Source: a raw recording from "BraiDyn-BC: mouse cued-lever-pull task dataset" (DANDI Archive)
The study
An open collection combining wide-field calcium imaging of mouse dorsal cortex with behavioural measurements over 15 sessions. Water-restricted, head-fixed mice learn to pull a lever with the right forelimb within 1 s of a tone and hold it for a water drop.

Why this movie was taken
It is one recording of many, an excerpt of training day 1, not chosen for its content. The mouse is an awake female, VGluT1-Cre::Ai162, 109 days old, with GCaMP6s in excitatory neurons, imaged through the intact skull (population signal, not single cells). Olfactory bulbs at top, visual cortex at bottom, left hemisphere on the left. Left panel: blue-excited fluorescence, fixed contrast. Right panel: blue minus violet dF/F against each pixel's 25th percentile in this clip, -4.6% (black) to +26.8% (white); brighter = more active, but some blood-flow signal remains on vessels. Nine raw frames are averaged per frame, about 0.3 s apart, 0 to 59.4 s; brief events are blurred. Scale not recorded. Tones (0.2 s): successful pull 26.4, 57.0 s; pull too short 3.8, 40.6 s; missed 9.7, 35.2, 51.8 s. Water: 26.7, 57.5 s. Lever pulls and licks also occur outside trials.

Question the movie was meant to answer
How does activity across dorsal cortex vary over time, and does it relate to tones, pulls, licks, water or body movement?

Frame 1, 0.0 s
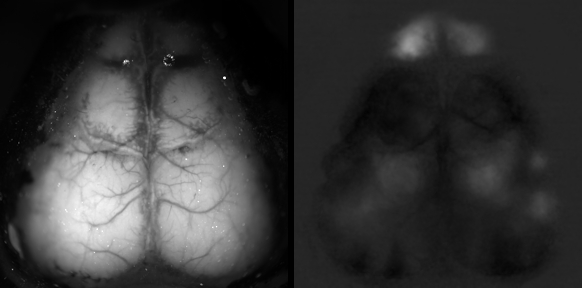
The excitatory neurons of the dorsal cortex and olfactory bulbs are being filmed as populations. Their GCaMP6s brightens when spiking and synaptic input raise calcium, and it decays over roughly a second, so each pixel sums many cell bodies, dendrites and axons. Known anatomy places motor areas in front, somatosensory areas in the middle and to the sides, and visual cortex behind, with callosal fibres linking the hemispheres. Pulling with the right forelimb should engage left sensorimotor cortex most directly, but licking, whisking and arousal can recruit much wider territory. On this first training day, the clip tests whether tones, pulls and water leave distinct patterns on top of that ongoing activity.

No tone has sounded yet, and no lick, pull or appreciable body movement is recorded, so the present pattern is not evoked by a trial in this clip. The olfactory bulbs are the most active region, the left more than the right, probably driven by sniffing or odour input to mitral and tufted cells. Paired patches in mid-cortex, probably limb or trunk somatosensory areas, are modestly raised and slightly stronger on the right, along with two small foci at the right lateral edge. Frontal motor cortex lies clearly below its baseline and posterior visual cortex slightly below, so activity there is low. The dark branching lines are vessels, where residual blood-flow signal limits interpretation.

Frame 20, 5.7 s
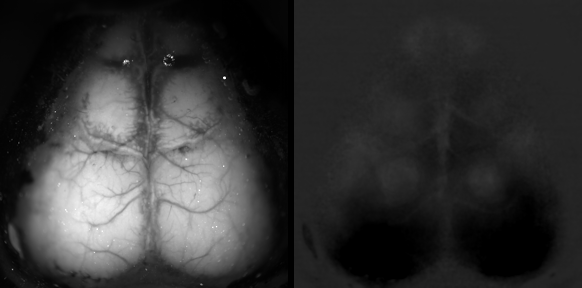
The dorsal cortex moves through several mostly two-sided activity patterns within six seconds, so excitatory populations fluctuate strongly before any tone. Frontal and posterior-lateral cortex rise together at 1.5-1.8 s while mid-cortex stays low. By 2.7-3.0 s activity is nearly confined to paired anterolateral strips, probably orofacial sensorimotor cortex. That is about half a second before the first recorded lick at 3.2 s, so the strips may be preparing tongue or face movement.

The mid-cortical patches, probably limb and trunk somatosensory areas, climb from below baseline at 3.0 s to about 5% at 3.3 s and 10% at 3.6 s while the mouse licks. The rise therefore begins before the 3.8 s tone and the too-short pull, although these may add to the peak at 3.9 s, shared with lateral frontal cortex. Touch, proprioception or a postural movement accompanying licking is the likelier drive, and the two-sidedness argues against a purely right-forelimb signal. The midline sinus flares with the licks, probably from brain motion. The patches outlast licking at 4.8 s, as the olfactory bulbs rise again.

By 5.7 s the patches have faded and visual cortex lies below baseline, as at 0.9 s, probably reduced activity, though residual blood-flow signal could contribute.

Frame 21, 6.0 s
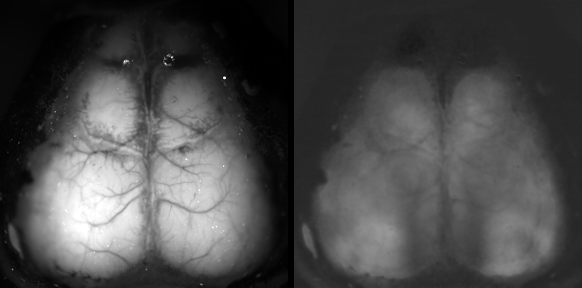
Excitatory populations across both hemispheres switch on almost together, with no tone, lick or pull close enough to trigger them. Visual cortex changes most: within one averaged frame it goes from below baseline to the brightest part of the cortex, a gain of at least 13-16%, while the frontal motor areas and lateral cortex also rise. Cortex beside the posterior midline, probably retrosplenial, gains slightly more than frontal cortex but starts from a deeper low, so it ends less bright. The mid-cortical patches no longer stand out, and the olfactory bulbs dip, so this is not a uniform change in brightness.

A swing this large in about 0.3 s fits GCaMP6s following a synchronous burst of spiking and input, and is too fast for blood flow alone. It also makes reduced activity the likelier cause of the earlier visual dip. Slow-wave-like bursts alternating with silent periods also occur in other rodents at rest while awake (PMC9722264). That fits the low recorded body movement better than a movement trigger does. Thalamic and long-range cortical connections could coordinate it; an untracked visual input is also possible.

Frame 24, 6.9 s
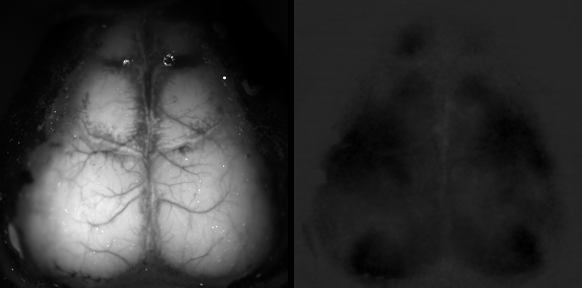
The widespread burst ends almost as abruptly as it began: excitatory populations hold or slightly strengthen their activity to 6.3 s, most clearly in visual and frontal motor cortex, then quieten in both hemispheres. By 6.6 s only weak activity remains in medial frontal and posterior-lateral cortex, and by 6.9 s most of the cortex is near or below its baseline. The deepest lows are in the anterolateral strips and in a compact part of each visual cortex, the right one having dimmed ahead of its surroundings. Thus the shutdown is broad but staggered.

GCaMP6s decay can only follow a drop in calcium, so firing and input probably fell sharply, through inhibition, potassium currents or loss of thalamic drive. The low baseline suggests that ongoing activity was also suppressed, although imperfect blood-flow correction may deepen it. With no tone, lick or pull and little recorded body movement, this resembles the spontaneous active-to-quiet alternations of other awake recordings more than the end of a movement.

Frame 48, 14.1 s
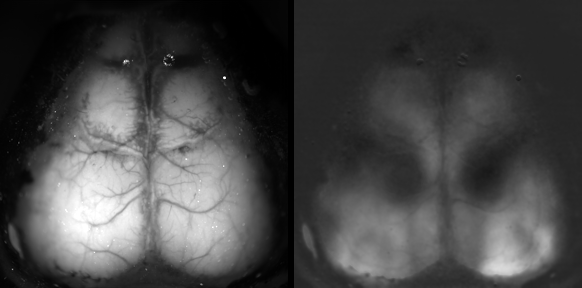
The excitatory populations return within about 0.6 s of the shutdown, as a succession of two-sided networks. At 7.5 s visual cortex jumps from its floor to about 14%, more than in the 6 s burst, with retrosplenial cortex and the anterolateral strips, while the mid-cortical patches stay suppressed. By 8.1 s only the strips and the rim of visual cortex, probably higher visual areas, remain active. At 9.0-9.3 s the patches become the strongest cortical signal, alongside the olfactory bulbs, as the mouse licks at 9.0-9.2 s. This precedes the 9.7 s tone, so the tone did not cause it. The similar rise at 3.3 s also came with licking, which points to movement-related touch and posture.

After the missed tone, that activity simply decays to a low at 10.5 s with no new response. Frontal activity returns anterolaterally at 11.7 s and bursts across the motor areas at 12.6 s, to about 14%, without a tone, lick or pull, then fades by 13.2 s. At 14.1 s visual, retrosplenial and medial frontal cortex are active, a posterior part of right visual cortex most, while the patches are low again. Callosal and shared thalamic input probably keep the hemispheres matched. Somatosensory patches during licking and visual or frontal bursts without it look like alternating states.

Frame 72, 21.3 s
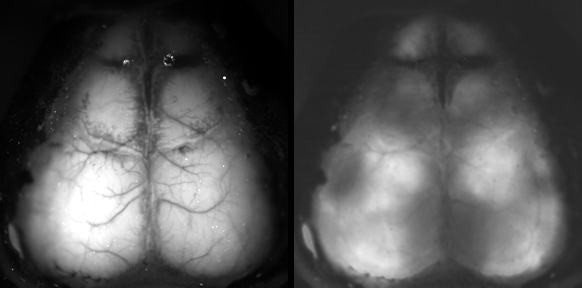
Excitatory populations pass through a movement-linked somatosensory episode, a quiet spell broken by a visual burst, then a broad active state, all without a tone. Licking and pulling at 14.9-15.5 s bring up the mid-cortical somatosensory patches, to about 12% by 15.6 s, with lateral cortex, the olfactory bulbs and a midline sinus flare. At 16.5 s the bulbs are strongly active while anterolateral frontal cortex is suppressed, so bulb activity, probably sniff- or odour-driven, can part from cortical activity. At 18.0 s, with the mouse nearly still, visual cortex on both sides jumps from about 5% to 22% within a frame while the patches stay near baseline. By 18.9 s most of the cortex is low again.

Visual cortex is rising by 19.8 s. The patches and bulbs join at 20.1 s as the mouse licks and pulls, and the sinus and its tributaries flare. That vessel-shaped signal is gone by 20.7 s, so brain motion during licking is likelier than blood volume. Pulls continue at 20.7 and 21.4 s, body movement reaches its highest level of the clip, and by 21.3 s the patches and visual cortex reach about 20% on both sides. A left lateral area, perhaps whisker cortex, and retrosplenial cortex lag. Movement with arousal probably drives this state; the somatomotor-visual opposition is not fixed, since both networks are now active together.

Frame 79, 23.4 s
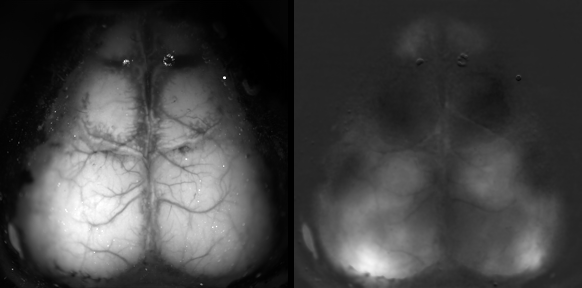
The broad active state peaks and then winds down region by region, with excitatory populations quietening at the front first and in posterior visual cortex last. The mid-cortical somatosensory patches strengthen on both sides to 21.6-21.9 s, about 25%, and remain strong at 22.2 s. Their plateau coincides with the last recorded lever pulls, at 21.4 and 21.8-22.0 s, so limb movement and its sensory feedback probably sustain it. The left leads the right only slightly, so the drive is not confined to the pulling forelimb. Frontal cortex is already weakening by 22.2 s, and its anterolateral parts fall below baseline by 22.8 s. The patches fade to a modest signal by 23.4 s, while the posterior-lateral edge of visual cortex stays strongly active, most on the left. The bulbs outlast frontal cortex, then fade too.

Over about a second, the patches' decline could largely be GCaMP6s calcium clearing after pulling and its feedback stop, unlike the sharper shutdown near 6.6 s. The visual foci probably still receive input, from untracked visual stimulation or sustained arousal. Frontal suppression may reflect inhibition or lost thalamic drive, though residual blood-flow signal could deepen it. The next tone is at 26.4 s, so the whole sequence is uncued but movement-linked.

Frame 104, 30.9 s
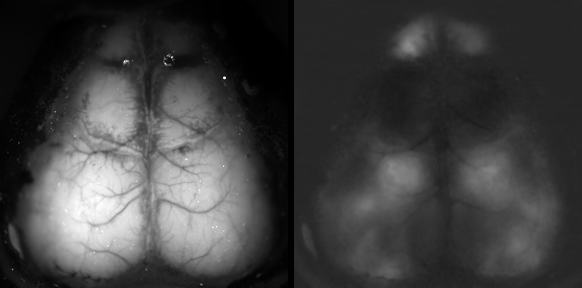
The first rewarded trial falls within an activity sequence that began before its tone. At 24.6 s most excitatory populations are quiet except along the posterior visual edge. By 25.8 s, 0.6 s before the tone, frontal cortex is strongly active on both sides, most anterolaterally, so the tone cannot have started it. No lick or pull is recorded then and body movement is low, so this is probably preparation or spontaneous drive, and it is already falling when the tone sounds.

Pull, licking and water all begin at 26.7 s. The somatosensory patches then climb from near baseline to about 14% by 27.6-27.9 s, joined by frontal and lateral cortex and the bulbs. Pull, reward, licking and arousal overlap too closely to separate. The midline sinus stays raised through the lick bout to 29.4 s, which favours brain motion from licking over blood volume.

The patches dip by 28.5 s and are driven again: after a second pull at 28.8-29.0 s the left reaches 14% while the right stays near 9%, and both rise after a brief pull at 30.5 s. GCaMP6s decay cannot produce these rebounds. The left bias at 29.4 s fits right-forelimb feedback, but it is gone after the next pull, so two-sided posture probably contributes. By 30.9 s licking has stopped, frontal cortex is slightly below baseline and the bulbs have brightened.

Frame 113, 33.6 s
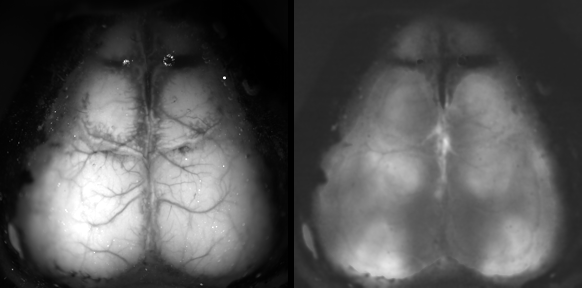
Excitatory populations let the post-reward somatosensory episode die away, pass through a near-silent second, then switch on across both hemispheres, again without a tone. The mid-cortical patches peak at 30.9-31.2 s and fade by 32.4 s, a pace GCaMP6s decay could largely set once input falls. The bulbs fade over the same period. Anterolateral frontal cortex is most suppressed at 31.8 s but slightly above baseline by 32.4 s, probably as inhibition lifts or thalamic drive returns. At 33.0 s the posterior visual foci are the clearest activity left.

The rise begins at 33.3 s, as the mouse starts a short, uncued lick bout at 33.4-33.6 s. By 33.6 s visual, somatosensory, frontal and lateral cortex are strongly active, retrosplenial cortex much less. This regional pattern supports real recruitment of neurons, but the midline sinus flares too, so brain motion may inflate the rise. As at 20.1 and 27.0 s, the flare comes with licking. No lever pull is recorded, so the patches do not need one to become active; tongue, face and postural movement with arousal are the likelier drive. The next tone, at 35.2 s, is still to come.

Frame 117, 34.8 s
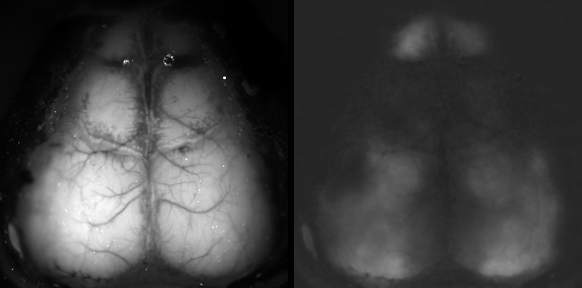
The excitatory populations hold their broad burst only briefly, then quieten from front to back, still before the 35.2 s tone. At 33.9 s the somatosensory patches and visual cortex are as active as before, or slightly more so on the right, while the midline sinus flare has largely gone. That separation supports real neuronal recruitment at 33.6 s, with the vessel signal probably a brief motion or blood-volume effect.

Frontal motor cortex weakens by 34.2 s and is near baseline by 34.8 s. A left lateral area, perhaps whisker cortex, also drops out early, while the patches and posterior visual edge keep a weaker signal. This repeats the order seen at 22-23 s, so frontal drive probably ends first and sensory input lingers, with GCaMP6s decay smoothing the fall.

The olfactory bulbs brighten instead, most on the left, which rules out uniform dimming and probably reflects sniffing or odour input. The coming tone will therefore reach a cortex that is already winding down.

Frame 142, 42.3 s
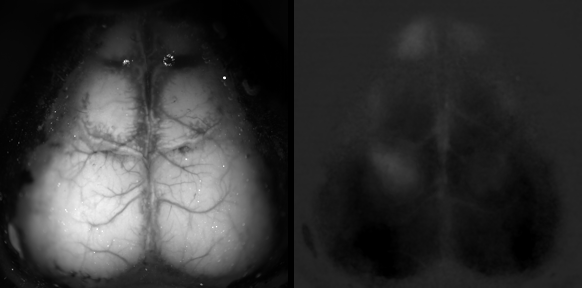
Excitatory populations re-engage around the missed 35.2 s tone, then pass activity from somatosensory to visual and frontal networks. Both mid-cortical patches rise from 35.4 s and reach about 14-16% at 35.7-36.0 s. The mouse licks at 35.5-35.7 s without pulling, so licking, perhaps prompted by the tone, can explain this; the missed tone at 9.7 s brought no such rise. A visual burst at 37.8 s hands over to frontal motor cortex at 38.1 s, about 15%, with little body movement and no lick or pull. A weaker visual-to-frontal sequence repeats at 39.6-39.9 s, when the patches are suppressed, again suggesting competing networks.

Visual cortex is already sinking below baseline at 40.5 s, before the 40.6 s tone, so the trial did not start that low. With licking at 40.9-41.5 s and the too-short pull at 41.0 s, the patches become active, the left more. The sinus flares with the licks as surface glints shift, favouring brain motion there. By 42.3 s only the left patch remains raised in an otherwise suppressed cortex. That asymmetry fits fading touch or proprioceptive input from the right forelimb, though one trial cannot establish it.

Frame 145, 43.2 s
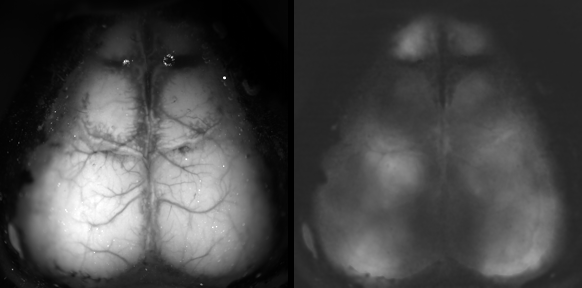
Excitatory populations leave the suppressed state in steps, with the left somatosensory patch leading. It strengthens by 42.6 s while the rest of cortex only climbs back toward baseline. By 42.9 s activity has spread across both hemispheres, and by 43.2 s the left patch, right lateral cortex and posterior-lateral visual edges are strongest. Frontal motor cortex rises only modestly and retrosplenial cortex stays low. The olfactory bulbs brighten too, the left more.

GCaMP6s decay cannot brighten the patch, so it receives fresh input, and an uncued lever pull is recorded at 42.5 s. A left-leading rise at the moment of a right-forelimb pull without licking is the closest this clip comes to a limb-specific signal, though it is a single case. The right hemisphere instead shows a diffuse lateral rise, possibly including whisker cortex, so the two sides are less matched than in earlier bursts.

No tone falls here, and the midline sinus does not flare as it did with the licks at 33.6 s. A large motion or blood-volume artefact is therefore less likely, and the patch does not need licking to respond. Movement or arousal could spread the activity onward.

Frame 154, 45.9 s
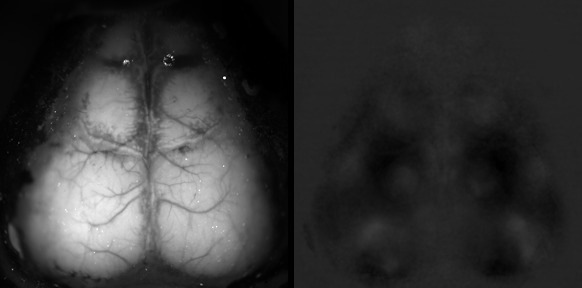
Excitatory populations let the somatosensory-led activity fade, then fire a brief burst through the complementary network before falling silent, with no tone, lick or pull nearby. By 43.8 s the left patch has weakened while lateral and posterior visual cortex on both sides peak. The bulbs are gone by 44.4 s, and retrosplenial cortex has dipped below baseline.

Frontal motor and lateral cortex rise at 44.7 s, and by 45.0 s frontal, lateral, visual and now retrosplenial cortex are active together. The mid-cortical patches do not join: the right is low, about 2%, the left merely keeps a declining 5%, and the bulbs stay quiet. The sinus remains dark, so a motion or blood-volume flare is unlikely. The patches are probably inhibited or lack thalamic input while long-range connections recruit the rest.

The burst is gone by 45.6 s, as abruptly as the one at 6 s, so firing probably stopped almost synchronously. By 45.9 s the somatosensory zones and posterior visual cortex are deepest below baseline, but a small core in each patch is spared, perhaps a different body-part representation.

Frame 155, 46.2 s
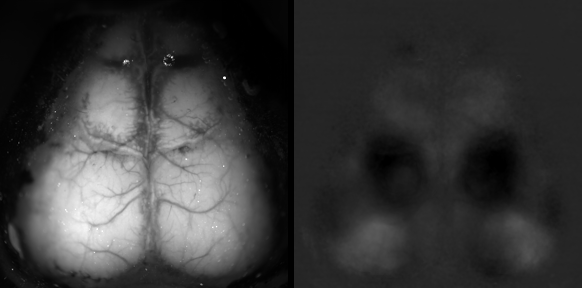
The excitatory populations split again into opposing networks: visual cortex switches back on in both hemispheres within about 0.3 s while the mid-cortical somatosensory areas sink further below baseline. Visual cortex, including posterior parts that were suppressed at 45.9 s, is now the most active region, though its medial part on the right lags. Frontal motor cortex and the strip beside the midline between the patches rise only slightly, and the bulbs stay quiet.

The somatosensory cores that seemed spared now fall below baseline too, the right nearly merging with its surround, so they were probably delayed rather than protected. GCaMP6s still clearing after the last burst may contribute, but so deep and local a low suggests ongoing firing is held down, by inhibition or lost thalamic drive, perhaps during limb stillness. Opposite changes on both sides, without a sinus flare, argue against motion or a global blood-flow effect. No tone is near, so the visual rise is probably spontaneous or arousal-linked, although untracked visual input is possible.

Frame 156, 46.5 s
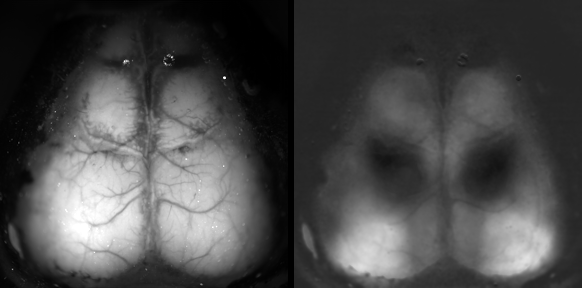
The visual-network rise becomes a near-global burst, with excitatory populations in both visual cortices jumping to strong activity within about 0.3 s. The medial part of right visual cortex, which lagged at 46.2 s, has now joined, so the hemispheres nearly match again. Frontal motor, retrosplenial and lateral cortex, and the strip between the patches, rise moderately, while the bulbs stay quiet. This resembles the uncued burst at 6.0 s, suggesting a recurring visual-led pattern.

The mid-cortical somatosensory areas are the exception. They lift slightly, but their cores remain below baseline, deepest on the right and in the anterolateral part on the left. Weak recovery or light scattered from active neighbours could explain the lift. Being held out of so broad a burst suggests local inhibition or missing thalamic drive, probably with little limb input. The sinus stays dark, and although glint edges hint at slight motion, that cannot explain this regional pattern. No tone is near; arousal, movement or untracked visual input remain possible triggers.

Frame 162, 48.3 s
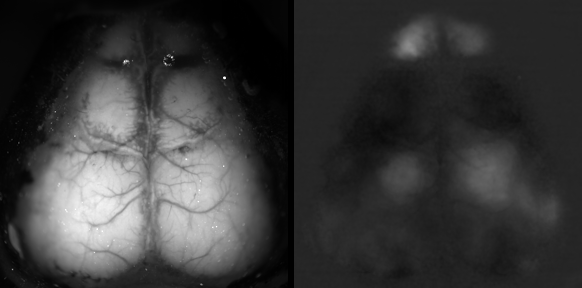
Excitatory populations hand activity from visual to frontal motor to somatosensory cortex in about a second, with no tone nearby. At 46.8 s frontal motor cortex on both sides becomes strongest, about 13-16%, as visual cortex drops, faster than GCaMP6s clearance alone readily explains, so motion may contribute. The mid-cortical patches are still low then, but emerge by 47.1 s, the left first, and are strong on both sides at 47.4-47.7 s, as visual and retrosplenial cortex quieten.

The mouse makes an uncued pull at 46.9-47.4 s and licks at 47.0-47.3 s. Frontal cortex is therefore recruited as the movement begins, and the patches follow, the order expected if touch and proprioceptive feedback then reach limb or trunk areas. The midline sinus flare peaks at 47.1 s with the licks, probably brain motion. The patches' earlier suppression fits the absence of any recorded pull or lick before it. Arousal or thalamic switching could still help order the networks.

By 48.3 s the patches are fading, the right lingering with a strip of right posterior-lateral cortex, while frontal cortex falls below baseline. The bulbs, left strongest, stay active, probably through sniffing.

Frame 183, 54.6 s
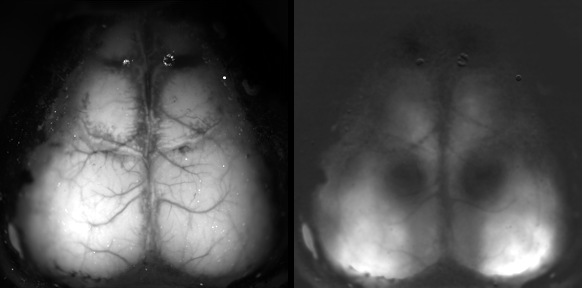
Excitatory populations fall largely quiet, then pass activity from somatosensory to visual cortex across a missed trial. At 49.2 s most of cortex is at or below baseline, with only weak frontal and lateral foci. By 50.4 s left visual cortex is active while posterior right visual cortex stays suppressed. Callosal and shared thalamic input thus does not always keep the hemispheres matched; in other mice monocular visual cortex is also less two-sided than the midline (PMC6510533).

At 51.0 s the mid-cortical patches rise on both sides from below baseline to about 8%, with the bulbs and a strong midline sinus flare. The mouse is licking at 51.0-51.2 s, 0.6 s or more before the 51.8 s tone, so the tone did not start it. The patches dip slightly by 51.9 s and regain about 10% at 52.2-52.8 s, mainly on the left, although no lick or pull answers the tone. A tone-prompted postural movement or a direct tone effect is possible, but this is one small rise.

Visual cortex then takes over by 53.1-53.7 s, about 18%, and after a dip jumps to about 24% at 54.6 s, when the mouse is nearly still. Medial frontal cortex joins while the patches and bulbs return to about baseline. Glint edges suggest slight motion, but such different regional changes favour network switching, perhaps driven by arousal or untracked visual input.

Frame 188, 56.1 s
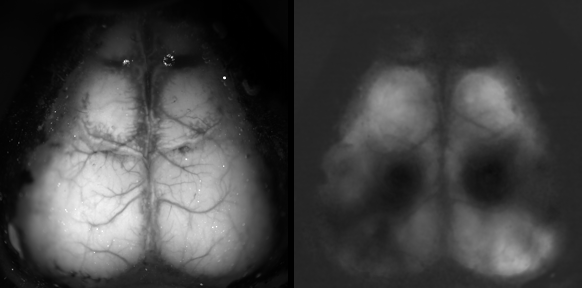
Excitatory populations hand activity from visual to frontal motor cortex, while the mid-cortical somatosensory areas are held further down. Visual cortex loses much of its signal by 54.9 s, perhaps too fast for GCaMP6s clearance alone, and glint edges suggest slight motion may add to the drop. Frontal motor cortex rises on both sides, leads the left hemisphere by 55.2 s and includes the anterolateral strips by 55.5 s. It stays active to 56.1 s, so this is sustained drive. No lick or pull is recorded and body movement is near its lowest of the clip, so preparation, arousal or small face movements are likelier than ongoing action.

The somatosensory suppression spreads into lateral cortex, although a left lateral area, perhaps whisker cortex, is recovering by 56.1 s. Left visual cortex falls to about baseline while the right stays active, near 10%, reversing the 50.4 s asymmetry, so each side probably receives partly separate input.

The 57.0 s tone, which will be answered, is still to come. Frontal activity also preceded the tones at 3.0, 25.8 and 39.9 s, all followed by pulls, whereas the missed tones came near somatosensory activity or a wind-down. Frontal readiness might favour responding, but these are few trials, and the frontal bursts at 12.6 and 38.1 s were followed by no pull for over two seconds.

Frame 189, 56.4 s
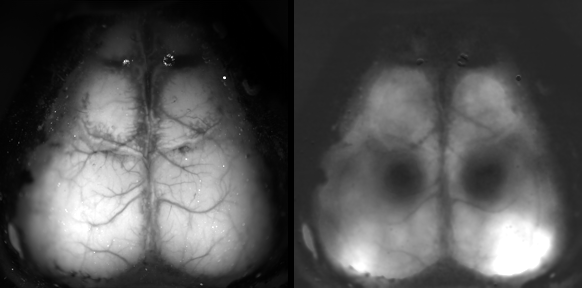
Excitatory populations in visual cortex fire a strong burst about 0.6 s before the 57.0 s tone, so the tone cannot have caused it. Right posterior-lateral visual cortex, already active, intensifies to the top of the signal range. Its left counterpart jumps from near baseline to about 21% in about 0.3 s, so its earlier silence was probably a delay rather than lasting independence. Retrosplenial cortex joins strongly, gaining about 9% to reach 14-17%, and lateral cortex rises slightly. Frontal motor cortex holds its level, so visual cortex takes the lead again.

The somatosensory suppression shrinks to a core on each side, now lifted to about baseline but still excluded, as at 46.5 s, probably by inhibition or weak limb input. No lick or pull is recorded, which fits the second explanation. Tissue beyond the cortex also brightens slightly and glint edges appear, so motion or a light change may explain part of that lift, but not the visual focus. Arousal or untracked visual input could be the trigger. The answered tone will thus meet a visual-led state with frontal cortex still active.

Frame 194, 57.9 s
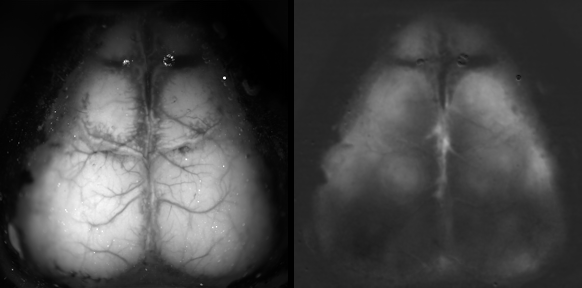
Excitatory populations swap the visual-led state for a lateral, frontal and then somatosensory pattern across the second rewarded trial. Visual cortex loses most of its burst by 57.0 s, so its decline starts before the tone. A compact lateral focus on each side begins to emerge at 56.7 s, peaks at 57.0 s, the right stronger, and fades from 57.3 s. Because it starts before the tone and the other six tones show no comparable focus, a pure tone response is unlikely. Whisker or secondary somatosensory cortex during movement is more plausible, with auditory cortex adding at the tone still possible.

The somatosensory cores stay low until 57.3 s, then lift by 57.6 s, after the pull begins at 57.4 s and with licking and water at 57.5 s. By 57.9 s the left forms a distinct focus and the right a more diffuse one, a modest asymmetry that could include right-forelimb feedback from the pull. Anterolateral frontal cortex and the bulbs are active too, probably with licking and sniffing. Visual cortex sinks to baseline on the left and stays just above it on the right.

The sinus flares as licking starts, which suggests brain motion. This broad but weak pattern resembles the one after water at 27.0 s, though pull, reward and licking remain inseparable.

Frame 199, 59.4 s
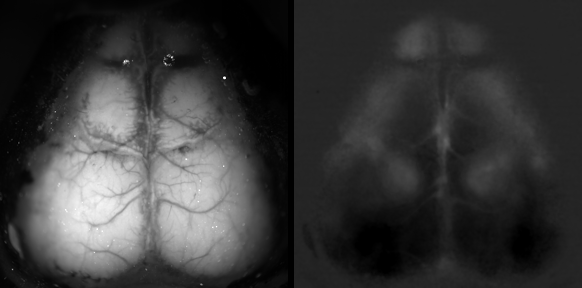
Excitatory populations let the post-reward activity fade everywhere while visual cortex sinks far below baseline. Frontal and lateral cortex weaken steadily from 58.2 s. The left somatosensory patch holds about 6% and the right sharpens to match or slightly exceed it by 58.5-58.8 s. The matched sides argue against a purely right-forelimb signal; two-sided limb, trunk or postural input is likelier. By 59.4 s the patches have fallen to about 3%, no stronger than frontal cortex, at a pace GCaMP6s clearance could largely set after the pull ends at 58.3 s. Licking continues to the end, so licking alone does not hold the patches up.

The olfactory bulbs stay modestly active, left most, probably with sniffing. The visual low suggests withdrawn drive or inhibition, although delayed blood inflow after the 56.4 s burst could deepen it if imperfectly corrected.

Across this clip, cortical activity is mostly recurring network switching tied to movement. Every recorded lick bout, with or without a pull or tone, brings the patches and bulbs up, whereas most large visual and frontal bursts come without licks or pulls. Nothing seen is clearly specific to tone or water.

